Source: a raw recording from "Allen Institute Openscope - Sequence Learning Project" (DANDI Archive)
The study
Head-fixed mice on a running wheel passively watch three 2 s greyscale natural movie clips (A, B, C) while two-photon microscopy images four visual cortical areas at two depths each. Training sessions repeat A-B-C for 50 min; sessions with random order come before and after. The study asks whether cortical neurons come to predict a learned sequence.

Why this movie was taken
It is one of many recordings, not chosen for what it shows, so it may be uneventful. It is a training session (repeats 182-192 of 500, one earlier training session on record), 18 min in. Awake male mouse 686381, Cux2-CreERT2;Camk2a-tTA;Ai93(GCaMP6f); anteromedial visual cortex (AM), 157 um deep. GCaMP6f in upper-layer excitatory neurons brightens when a cell fires. Left: fluorescence. Right: same field as dF/F against each pixel's median in this clip, black 0% to white +36%; flickering speckle is noise. 142 frames over 59.32 s (about 0.42 s apart), each averaging 4 raw frames; motion-corrected, smoothed; pixels 1.2 um. Clips run back to back: C from 0.8 s, A from 2.8 s, B from 4.8 s, each recurring every 6 s. Mean running speed: 36 cm/s in 0-3 s, 3-6 cm/s until 12 s, then 0-1 cm/s.

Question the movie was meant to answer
Which cells, if any, change in brightness, when, and is there any relation to the clips or to running?

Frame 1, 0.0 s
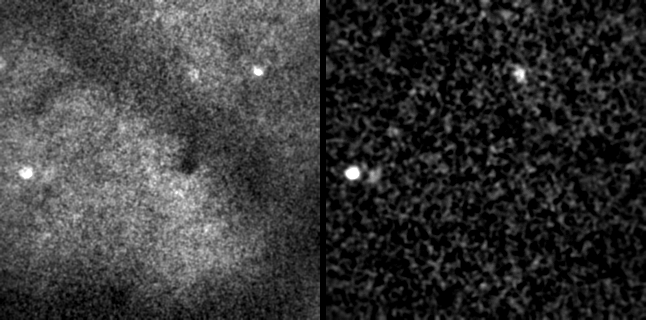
This is a patch of layer 2/3 in AM, a higher visual area, where excitatory neurons combine visual input with signals about running and arousal. When one of them spikes, calcium enters through voltage-gated channels and GCaMP6f brightens, then fades over several hundred milliseconds as calcium is cleared, so each flash reports recent firing, probably a burst. The diffuse glow is mostly neuropil, the mesh of dendrites and axons around the somata. Blood vessels probably cast the dark diagonal band, since blood absorbs light and carries no indicator.

The mouse has seen A-B-C many times, so cells could respond to image content, anticipate the next clip, or follow running. Clip-locked firing should recur every 6 s, whereas running-linked firing should fade as the animal stops.

Clip B is now just over 1 s in and the mouse is running fast, yet activity is sparse. One soma near the left edge is far above its median, a dimmer neighbour just beside it is mildly raised, and a cell in the upper part of the field is also active. The other very bright soma, upper right, shows no dF/F increase, so its brightness is close to its usual level, perhaps from high indicator content or sustained calcium. One frame cannot separate clip B from running as the cause.

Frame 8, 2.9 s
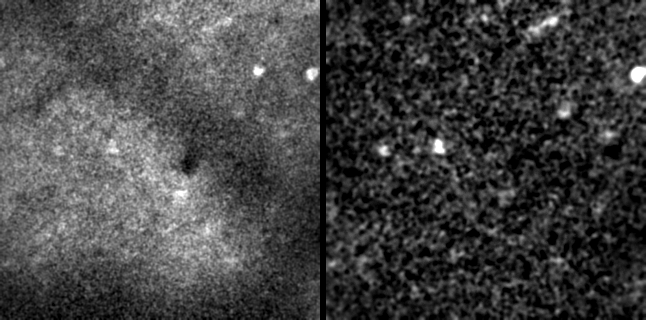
Different neurons take turns firing through clip C, each for a second or so, while the mouse is still running fast. The left-edge soma stays active past C's onset at 0.8 s and is nearly back to baseline by 1.7 s. A soma in the upper half, just beside the one active at 0.0 s, peaks at 1.3 s, 0.5 s into C. A soma near the top switches on at the same moment, stays strongly lit through 2.1 s and is still fading at 2.9 s. A right-edge cell lights at 2.1 s, then saturates the scale through 2.9 s. Its early ring shape fits GCaMP6f filling the cytoplasm but not the nucleus. Weaker cells join late in C, including two left of centre, one rising at 2.9 s. An elongated patch near the top, new at 2.9 s, may be a dendrite or adjoining somata.

Running was shared throughout, so it alone does not explain this staggered order; cells tuned to different moments of C could. The right-edge cell began before A (2.8 s), so A did not start it, though anticipation remains possible. C's return at 6.8 s, with slower running, will test this.

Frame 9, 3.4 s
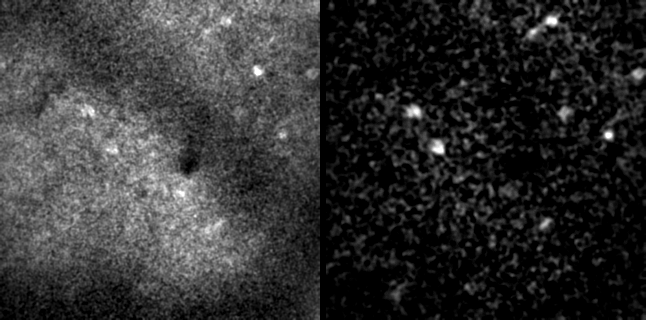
The active set turns over as clip A begins, but the mouse also slows sharply at about 3 s, so this one transition cannot separate image content from running. The right-edge cell has probably stopped firing or nearly so: it drops from saturation to a much weaker residue in one 0.42 s step, about as fast as GCaMP6f usually fades once calcium entry ends. Of the two cells left of centre, the outer one is back to baseline while the inner stays bright, and a soma above them turns on. A small, compact source near the right side brightens from a faint signal at 2.9 s, before the slowdown.

The elongated patch near the top now resolves into two spots, favouring adjoining somata over one dendrite, though two bright stretches of a process remain possible. The whole field also dims, but by as much in its darkest parts, the vessel shadow and margin, as in bright tissue. That fits leaked screen light changing with the clip better than a fall in neuropil calcium, so it says little about running. A returns at 8.8 s, without this abrupt deceleration.

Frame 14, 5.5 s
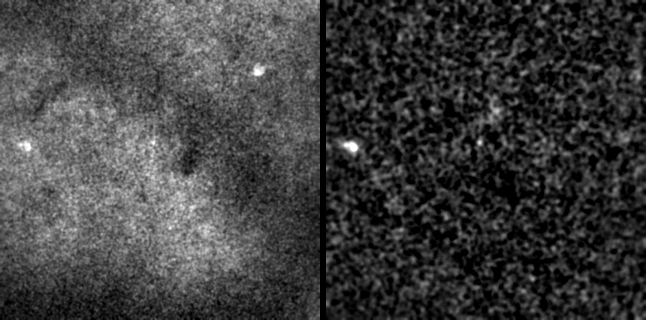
Clip A is crossed by a relay of brief firing, and the active set turns over again as B begins. The two cells left of centre fade by 3.8 s as two somata below them switch on together; these are bright through 4.2 s, and by 4.6 s only one leaves a residue. A lower-left cell and another on the upper right take over, both somewhat weaker by 5.0 s. The right-edge cell re-brightens from 3.8 to 4.6 s, so its drop at 3.4 s was a pause, not the end of its firing.

At 5.5 s, 0.7 s into B, an upper left-edge soma lights strongly. It lies about 30 um above the left-edge soma that was active when the movie opened, so it is a second neuron and not yet a repeat of that response. The inner neighbour seen at 0.0 s is only faintly raised. The mouse has slowed to 6 cm/s or less, so fast running is not required for this cell.

The field is dimmest at 4.2 s and bright again 0.7 s into B. Its darkest regions swing about as far as bright tissue, so most of this is probably screen light following the clip, not neuropil firing.

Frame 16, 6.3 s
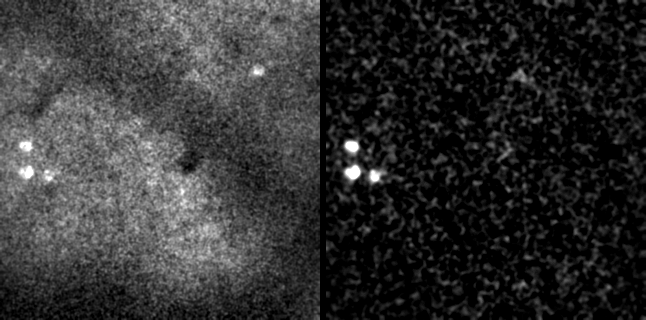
A small group of neighbouring neurons is recruited one after another in the second half of clip B, while activity elsewhere stays sparse. The upper left-edge soma fires more strongly by 5.9 s and still saturates the scale at 6.3 s. The inner soma climbs from faint to bright at 5.9 s, and the lower left-edge soma jumps from near baseline to saturation by 6.3 s. Separate onsets in resolved cells argue against light spreading from a single source. These neurons lie only 25-45 um apart, so shared input or local excitatory connections could link them; in mouse visual cortex, neurons with similar responses are more often connected [PMC11981947]. Tuning to successive moments of B would look the same.

The lower left-edge and inner somata are the pair that was lit at 0.0 s, 1.2 s into the previous B. Their return 1.1-1.5 s into this B, with the mouse moving slowly, favours firing linked to B over fast running. The upper left-edge soma was not evident at that phase before, so its response may vary between repeats. B's return at 10.8 s will test all three.

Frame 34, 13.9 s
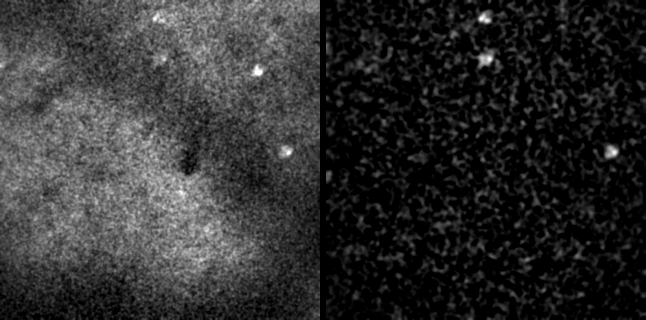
As the mouse slows to a stop, activity thins, and a different right-edge neuron becomes the most active cell. It lies about 100 um from the one that fired through the first C and A, and it was silent then. It is weakly active 0.8 s into C (7.6 s), saturated from 8.0 s to A's onset, dims by 0.9 s into A, then saturates again at 10.1 s. It is silent in B and active again 1.1 s into the next C (13.9 s). It fires at 0-4 cm/s, so running is not required. Because the order is fixed, tuning to late C cannot be told from anticipation of A, but the late-A firing is a second bout.

Late in A, a soma below centre repeats its earlier response (10.1 s), and the upper-right neuron returns as A gives way to B. In B the left-side group responds more weakly but in order: the upper left-edge soma at 11.4-12.2 s, then the lower one at 12.6 s. Two upper neurons light in the latest C; the topmost also fired in the first C.

About three cells are bright per frame until 12 s, against five to six in the first 6 s. Running, or the arousal that goes with it, may therefore have recruited cells that the clips alone do not. The broad clip-linked swing is as large in the darkest regions as in tissue, pointing to screen light.

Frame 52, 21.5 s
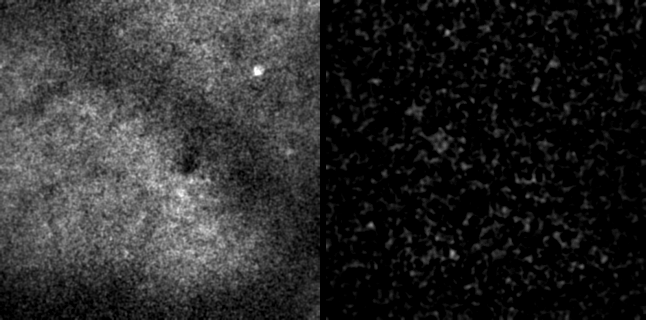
The right-edge neuron keeps returning around clip C, but its firing window shifts between repeats. It is active 1.1-1.5 s into C (13.9-14.3 s), off by 14.7 s and silent through A, so its late-A bout does not recur every time. It then fires twice in the next C: strongly at 18.9 s, only about 0.1 s into the clip, off at 19.4-19.8 s, and saturated at 20.2 s before falling again. Such strong calcium so soon suggests that the first bout began around the B-to-C transition, too early for tuning to late C alone. Expectation of C could advance the onset, but so could a response late in B or ordinary trial variability.

In B, the left side is recruited in sequence again: a lower-left neuron at 17.2 s, the upper left-edge soma at 17.7-18.1 s and the lower left-edge soma at 18.5-18.9 s. A soma below centre returns faintly late in A, and the upper-right neuron flashes at the A-to-B boundary (16.8 s). A soma low in the field fires early in A at 15.1 s and again at 21.0 s, as it did at 9.3 s. Of the two upper neurons, only the topmost responds in C, weakly at 19.8 s. All this happens with the mouse nearly still, which favours clip-linked input over running.

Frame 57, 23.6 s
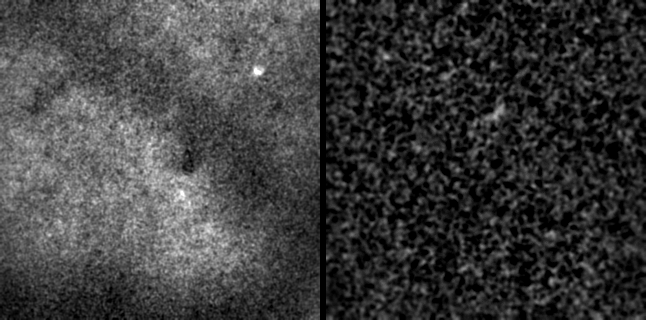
Clip A again recruits a brief relay, with neurons firing in turn while the mouse is nearly still. A soma below centre is active 1.1-1.5 s into A. The right-edge neuron begins rising at 21.9 s, peaks at 22.3 s and is back near baseline by 22.7 s. As it fades, the upper-right neuron flashes at 22.7 s and is nearly gone by 23.1 s, just into B. The soma below centre and the upper-right neuron fired at these phases in the first A too, which favours clip-linked firing over running.

The right-edge neuron thus fires in two bouts on some repeats, one around C and another later in A, as it did at 10.1 s. That would fit two preferred moments in the sequence better than a single anticipatory signal, although the preceding A brought no such bout.

By 0.8 s into B, the left-edge somata are still silent. An elongated source in the upper half, perhaps a process, is weakly lit at 23.6 s, as at this phase before. The field has brightened broadly, but by the same amount in its darkest regions as in tissue, so this is probably screen light and not evidence of input arriving without somatic firing.

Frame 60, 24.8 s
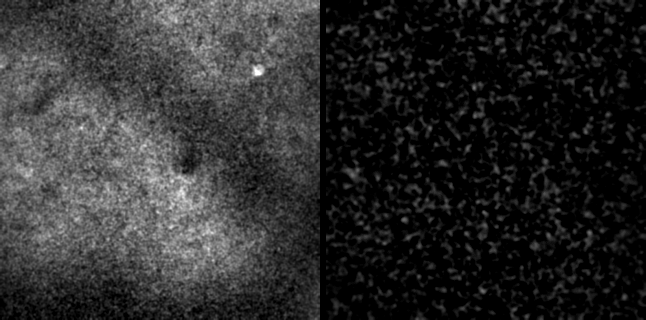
Clip B runs to its end this time with almost no strong somatic firing. The upper left-edge soma and its inner neighbour stay near baseline even 1.2-1.6 s into B, when they fired strongly on the first full repeat. For the upper soma this is the first failure in four full repeats, and the earlier responses had already shrunk. Its response therefore varies in strength, or perhaps depended on the earlier, more active state.

Two faint sources in the upper half take turns. The elongated one, perhaps a process, is fading by 24.0 s. The other persists through 24.0-24.4 s and is near baseline by 24.8 s; it is the soma that was active at 0.0-0.4 s, and it fires here at the same 1.2-1.6 s into B, so B still drives it weakly. The weak spot on the left at 24.8 s is the lower left-edge soma, slightly raised at the end of B, when it usually fires.

The right-edge neuron is still quiet at 24.8 s, so its early onset near 18.9 s is not a consistent anticipatory response. The whole field dims from 23.6 to 24.8 s, equally in dark and bright regions, as leaked screen light would.

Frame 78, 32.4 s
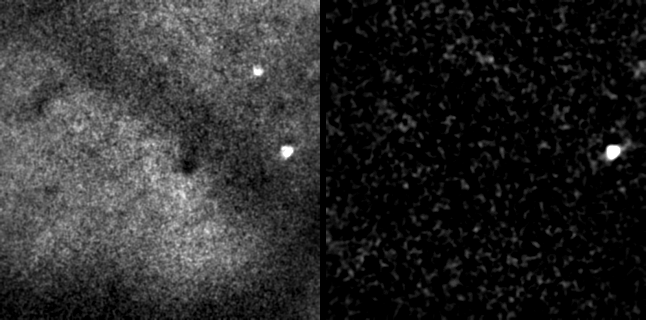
Clip B again recruits the left-side group, so these neurons have not stopped responding as the mouse sits nearly still. At 29.9 s, 1.1 s into B, three separate somata light together: the upper left-edge soma, the inner one most strongly, and the lower-left neuron. The lower left-edge soma joins only at 30.7 s, as the others fade, keeping its place at the end of B. This weakens my suggestion that the upper soma's response depended on the running state and favours a B-linked response that fails on some repeats. All are back to baseline by 31.1 s.

The right-edge neuron stays coupled to later C but varies in strength: weak at 26.1 s (1.3 s into C), near baseline at 31.1 s (0.3 s in), and saturated at 32.4 s (1.6 s in). With no early onset here, tuning to later C is simpler than expectation of C, although anticipation of A remains possible. It fires no clear bout in the A between them.

An upper-right neuron flashes at 28.6 s, late in A, at the position and phase seen at 22.7 s. The soma low in the field also fires again early in A (27.3 s). These short, repeated responses fit neurons tuned to particular moments of A.

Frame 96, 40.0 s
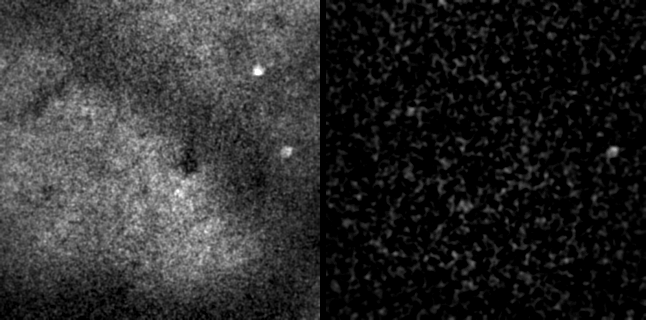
The right-edge neuron fires in C again, but earlier in the clip than last time, and then fires a separate bout in A. Its previous C response trailed into A's onset (32.8 s), and that A brought no new bout. Now it is strongly lit at 37.0 s, 0.2 s into C, and off by 37.9 s; in the previous C it was still saturated 1.6 s in. Its response is therefore coupled to C without a fixed moment, so tuning to later C, which I favoured at 32.4 s, is too narrow. From a weak signal at 38.7 s it climbs to a peak at 39.5 s, 0.7 s into A, and is fading at 40.0 s. A source at the upper-right margin accompanies the neuron in both Cs, perhaps sharing its input.

In B, the left-side group returns: the inner soma leads at 35.3 s with the lower-left neuron weaker beside it, the upper left-edge soma joins at 35.8 s, and the lower one is barely raised at 36.6 s. In C, the two upper neurons respond weakly 1.1 s in (37.9 s).

The soma low in the field fires 0.3-0.4 s into A at 33.2 and 39.1 s, as in earlier As. With the mouse nearly still, such repeated timing points to visual input.

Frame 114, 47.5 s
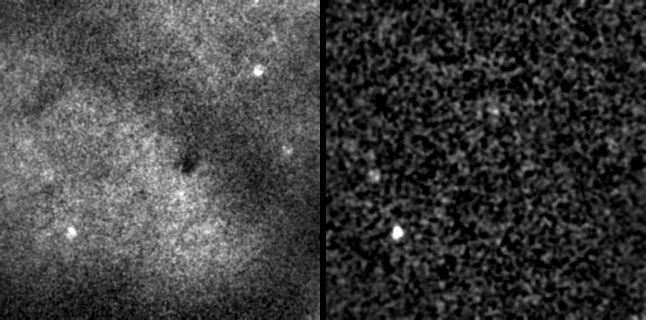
The AM network replays several of its earlier patterns with the mouse nearly still. In B, the left side fires as a sequence: the lower-left neuron at 41.2 s, the upper left-edge and inner somata strongly at 41.7-42.1 s, then the lower left-edge soma at 42.5 s as the inner one fades. At 43.8 s, 1.0 s into C, the right-edge neuron saturates and two upper neurons join it, matching the 13.9 s pattern at nearly the same phase. All are near baseline by 45.0 s. The right-edge neuron then fires a second bout in A, rising at 45.4 s, peaking at 45.9 s (1.1 s in) and weak by 46.3 s.

The lower-left soma, moderately bright 0.4 s into B at 41.2 s and faint by 42.5 s, saturates 0.7 s into the next B (47.5 s). This suggests a preference for early B or the A-to-B transition, with variable strength; the inner neuron responds weakly alongside it.

A source at the upper-right margin lights at 41.2 s but not with the right-edge neuron at 43.8 s; if it is the earlier one, my shared-input suggestion is weaker. The upper-right neuron again flashes at the A-to-B boundary (40.8 s).

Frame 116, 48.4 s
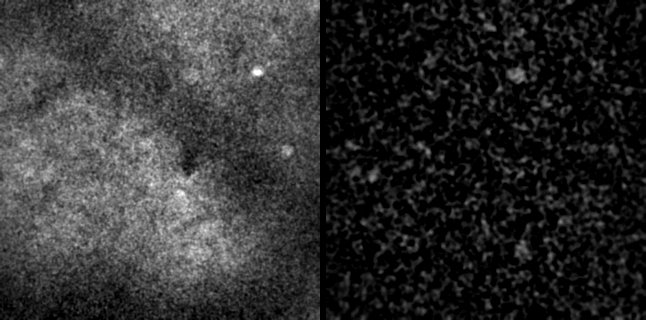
Clip B again recruits the left-side neurons in sequence, with the mouse nearly still. As the lower-left soma dims from saturation, the inner left-side neuron climbs from weak to strong at 48.0 s, 1.2 s into B, and the upper left-edge soma rises with it. The upper left-edge soma has fired at nearly this phase in several earlier repeats, which strengthens the case for a B-linked response that sometimes fails. The lower-left neuron leading fits its suggested preference for early B. Staggered tuning to B's content or local excitation could produce this order.

By 48.4 s the lower-left and upper left-edge somata are near baseline and the inner neuron keeps only a faint residue, so firing has probably stopped. The tissue stays in register and in focus, so the drop is real. Of two faint patches at 48.4 s, the one in the upper half sits on the soma that fired 1.2-1.6 s into B at the opening and on several repeats since, and it is probably responding weakly again. The one below centre is seen once and stays uncertain. The lower left-edge soma does not join at this late phase. The field as a whole also dims, but no less in its darkest regions than expected for screen light.

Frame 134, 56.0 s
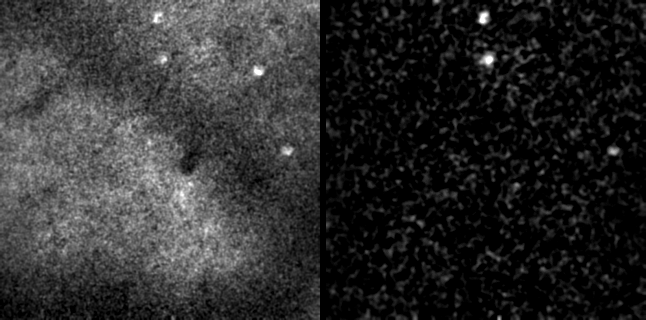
The AM network assembles its clip-C trio in both Cs here, with the mouse nearly still. In the first, the uppermost cell leads at 49.6 s, and by 50.1 s, 1.3 s into C, the second upper neuron and the right-edge neuron are saturated. At 56.0 s, 1.2 s into the next C, the two upper neurons fire strongly and the right-edge neuron more moderately. With 13.9 and 43.8 s that makes four close matches of phase, so coincidence is unlikely. The members vary in strength from one repeat to the next, which fits shared drive arriving through cells of variable gain. Shared drive from C's images could recruit them together, but the fixed order still leaves anticipation of A open.

Other clip preferences also hold. A soma below centre is active 1.4 s into A (52.2 s), its earlier phase, and the upper-right neuron flashes at the end of A (52.6-53.0 s). The lower-left neuron saturates 0.6 s into B (53.4 s), strengthening its early-B preference, and the inner left-side neuron joins at 53.9 s. The two left-edge somata stay near baseline through this B, so the group can be recruited in part. The right-edge neuron fires no bout in this A.

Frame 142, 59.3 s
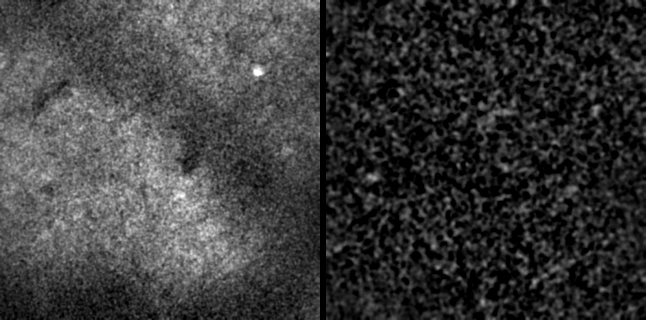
The right-edge neuron fires two separate bouts in one cycle with the mouse nearly still, so running does not gate it. Its C response is over by 56.4 s, as the two upper neurons also fall to baseline or a faint residue. It then stays quiet through 57.6 s before saturating at 58.1 s, 1.3 s into A, and is near baseline at B's onset. The gap argues against slow calcium clearance from C. Two preferred moments in the sequence fit better than anticipation of A alone, although the A bout has come in only about half the repeats.

Clip A also recruits other neurons in turn: a lower soma is active only at 57.2 s, as it has been early in every A, then one nearer the centre joins the right-edge neuron at 58.1 s, and the upper-right neuron flashes at 58.5 s as A ends. Each keeps the phase it had in earlier As.

The inner left-side neuron is faintly raised 0.5 s into B, but the movie ends before that group's usual phase. Brightness rises and falls across the field with the clips, as much in its darkest regions as in tissue, so screen light explains it better than neuropil. In this still period, sparse clip-linked firing of variable strength fits better than running.

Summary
Layer 2/3 of AM represents the movie sequence with a sparse, changing set of excitatory neurons. Most fire for about a second or less, at a repeatable moment of one clip but with variable strength. Such timed firing with changing gain is also known in V1, across weeks [PMC8397750].

In clip B, four left-side neurons fire in order: a lower-left one first, an upper left-edge and an inner one about 1 s in, a lower left-edge one near the end (41.2-42.5 s). They are nearly silent at 23.6-24.8 s. In C, two upper neurons fire about 1 s in, strongly at 13.9, 43.8, 50.1 and 56.0 s. In A, a low soma, one below centre and an upper-right neuron relay in turn. A right-edge neuron fires around C and, in about half the repeats, again in A.

More cells are active during fast running and just after it. The broad swing in brightness is as large in the vessel shadow and dark margin as in tissue, so it is probably leaked screen light, not neuropil.

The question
Many neurons brighten, and most of the recurring ones are tied to the clips. Above control level, the topmost upper neuron responds in all ten Cs and the low soma and upper-right neuron in all ten As. The upper left-edge and inner neurons each respond in seven of nine full Bs. From 4.8 s on, their phase is more consistent than shuffled cycles allow (p about 0.001 each). The response windows were chosen after seeing the data, so the counts are descriptive.

Running is not required for these responses, which recur at 0-1 cm/s. It probably matters nonetheless: five to six cells are bright per frame in the first 6 s and about 1.6 after 12 s, and about ten sources appear only early. One bout cannot separate running from arousal or chance. The fixed order leaves image tuning and anticipation inseparable here.

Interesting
1. The left-side neurons fire in sequence within B, and the later pair of groups lies only tens of micrometres apart. They could share input, excite one another or prefer successive images. In a random-order recording of this field two weeks later, these positions still respond in B after grey, A or B, and the two upper neurons about 1 s into C after grey. A learned predecessor is therefore not needed. I am confident of the order, less of the cause; holographic stimulation of one member would test local excitation.

2. The right-edge neuron fires in separate C and A bouts (56.0 and 58.1 s), and it is distinct from the right-edge cell of the first cycle, about 100 um away. In the random-order recording it often fires from late B into whatever follows, and sometimes in grey. It may carry a delayed B response plus other drive, and is not clearly anticipating C. Confidence is moderate; clip omissions would test it.

3. Running and recruitment may be linked. In a later training recording of this field, bright cells rise from about one to five per frame when a still mouse starts to move. Yet in other mice, running goes with lower average activity in AM, although individual cells vary [PMC8967903]. Some early-only positions respond to a clip at rest in the other recordings, so running may raise the gain of visual responses. Confidence is low to moderate; many bouts, pupil tracking and a shielded objective would help.

